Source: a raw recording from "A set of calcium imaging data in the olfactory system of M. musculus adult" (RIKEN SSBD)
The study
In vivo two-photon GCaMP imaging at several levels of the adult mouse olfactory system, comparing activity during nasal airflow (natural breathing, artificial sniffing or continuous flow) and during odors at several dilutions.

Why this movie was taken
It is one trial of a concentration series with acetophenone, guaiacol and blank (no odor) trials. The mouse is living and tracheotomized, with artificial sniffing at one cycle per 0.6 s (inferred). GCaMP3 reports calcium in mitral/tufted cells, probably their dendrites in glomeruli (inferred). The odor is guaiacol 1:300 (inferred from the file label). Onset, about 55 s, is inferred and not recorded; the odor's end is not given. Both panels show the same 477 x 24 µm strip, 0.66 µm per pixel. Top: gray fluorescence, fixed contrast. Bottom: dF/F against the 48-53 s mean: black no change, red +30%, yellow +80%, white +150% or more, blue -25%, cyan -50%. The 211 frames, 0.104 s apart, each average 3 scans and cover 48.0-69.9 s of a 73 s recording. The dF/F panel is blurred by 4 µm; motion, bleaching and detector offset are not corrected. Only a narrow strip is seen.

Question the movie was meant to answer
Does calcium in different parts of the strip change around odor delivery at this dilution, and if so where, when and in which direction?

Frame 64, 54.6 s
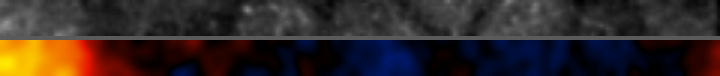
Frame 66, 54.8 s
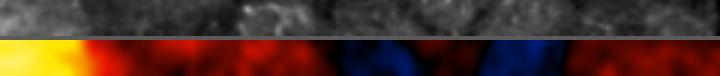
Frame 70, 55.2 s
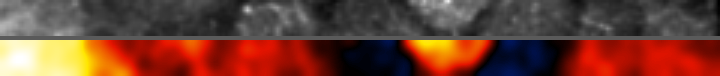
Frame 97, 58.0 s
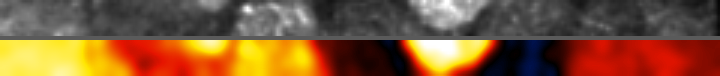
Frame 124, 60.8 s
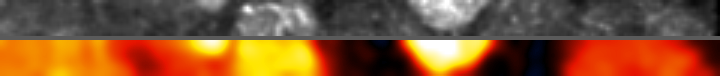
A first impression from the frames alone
The earliest-responding glomerulus sags smoothly and does not register the drop shared by the others. Seen: the end glomerulus fires first (54.5 s) and peaks by about 55.2 s. It then declines sniff by sniff, from a mean near 123% to about 63%. At about 60.8-61.8 s the wedge, clipped, ring-textured and far-end domains all fall within about a second, but the end glomerulus shows no matching step and still cycles near 50-77% at 63.6 s. The notes report no such sag at 1:2700 and 1:8100. Inference: its output follows odor concentration poorly at this dose. Its receptors may be near saturation, so a fall in odor changes little, while adaptation or presynaptic inhibition sets the slow slope. If so, one glomerulus would encode onset and persistence while others encode offset. Bleaching is unlikely because neighbours held or grew during the sag.

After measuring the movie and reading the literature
One odor-sensing glomerulus misses the odor's end
In one recording at the strongest smell dose shown, the first-responding spot in a strip of a mouse's smell center fades slowly, then keeps pulsing with each artificial sniff for about eight seconds after the signals of its four measured neighbors have fallen.

This rests on one glomerulus in one trial at 1:300, with no odor trace, so the cause is inferred.

Seen: the glomerulus at the left end of the strip responds first (54.5 s; wedge 55.1 s). Its sniff-averaged calcium tops out near 127% at about 56 s, a little later than first written, then slides to about 64% while the wedge holds and the clipped domain climbs. Near 60.9 s all four other measured domains fall, three of them sharply; the end does not (-2 points against -20 to -60). The test finds the end's fall at both weaker doses, and would miss only a fall below about 30%. Three seconds later the end keeps 80%, the others 28-59%. Motion, focus, saturation, blur and scan averaging do not explain this.

The weaker doses explain much of it. The end is already near 101% at 1:8100 and 108% at 1:2700, without the sag, and falls by half in 0.6 and 1.3 s; at 1:300 this takes about 8.4 s. Its first response precedes the far-end drop by about 6.5 s at every dose, so that drop is probably odor offset. The strongest clue is timing within the sniff. After offset at 1:300 the end still peaks 119-133 ms before the far end, close to its odor timing (160 ms), whereas before odor it peaks after the far end, and at both weaker doses it loses the odor timing within two seconds. It behaves as if still smelling guaiacol. An adapted, nearly saturated input kept active by residual odor is the best account (about 60%).

Measurements against it must be said. At 1:8100 the end falls faster than wedge, ring and clipped domains, though the most sensitive glomerulus should outlast them. So their tails are no measure of leftover odor, and slow shut-off after strong stimulation remains a rival (about 25%). Simple exponential washout is too fast. The wedge also lacks a sharp jump at weak doses. Dose and trial order may be confounded. Presynaptic inhibition is untested.

Sagging under strong drive is not special to this glomerulus: domains driven hard by acetophenone also sag. Nor is it new: PMC8059884 describes dose-dependent adaptation that differs among glomeruli and slow returns after offset, and PMC4585128 places habituation in the periphery. The 2009 paper on high-concentration adaptation and the source paper could not be read.

What is left is the contrast inside one strip: one glomerulus shows no fall and keeps odor timing while four neighbors report the end. Repeat 1:300 trials with a photoionization trace would decide it.

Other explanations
1. Slow shut-off in this glomerulus or its sensory neurons after a strong dose, with little odor left (about 25%). For: the end is not the slowest at weak dose, and the delay exceeds simple washout. Against: full-size cycling with odor-like timing; a purely passive tail is unlikely, but sniff-gated release in still-excited terminals is not excluded.

2. Presynaptic inhibition or bulb circuitry as main cause of the sag (about 10%). Untested here.

3. Partial depolarization block of sensory neurons: a sub-mechanism of the best explanation. Acetophenone ring collapse and re-emergence after 66 s (9 to 52%) fits, but so would spontaneous activity.

4. Bleaching, focus shift or saturation (below 3%): neighbors hold or rise, shift at most 0.05 sampled pixel.

5. Odor falling during delivery as sole cause (below 5%): wedge and clipped hold or rise.

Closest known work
Nearest opened: PMC8059884 (passages), glutamate imaging onto mouse mitral/tufted dendrites with 2-Hz inhalations. Same: steady inhalation-linked transients at low dose become highly adapting at higher dose in many glomeruli while others facilitate; some signals return slowly to baseline after offset. Differs: input indicator, other odors. Left as new: both features in one glomerulus in one trial, with no offset fall while 4 domains in the same strip fall.

PMC4585128 (opened, passages): GCaMP2 mice; responses fall after a 30-s odor while nerve-evoked responses do not, so habituation is peripheral. Differs: tests later pulses.

PMC11908152 (opened, passages): mitral/tufted glomeruli with monotonic and non-monotonic dose responses; says high-affinity receptors saturate as dose rises. Its non-monotonic effect is stated not to be rapid adaptation.

PMC3610170 (opened, passages): habituating sniff-by-sniff mitral/tufted calcium in mice.

Lecoq 2009, PMC6666444 (not available): known only through PMC4585128, which reports fast peripheral adaptation at high concentration in rats; probably the closest precedent for the sag.

PMC6397952 (abstract only): subsets signal concentration changes. PMC13066794 (abstract only): long post-odor activity, largely in cells distinct from ON cells.

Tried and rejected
Hidden step in the end: none beyond drift, but falls under about 30% are below detection. Bleaching, focus, saturation, clipping: rejected. Sniff-rate change: rejected, period 0.597-0.602 s in the end. Single-exponential washout: insufficient. Other domains' tails as a residual-odor meter: downgraded, because they outlast the end at 1:8100. Wedge sniff phase: dropped, the wedge is clipped during odor and its phase jumps after offset at all doses. Peak time 55.2 s: corrected to about 56 s. After about 69 s the end dips while wedge and clipped jump; cause unknown, and it makes the 8.4 s half-fall approximate. Baseline brightness across trials was not compared, because the gray display scale differs between movies.

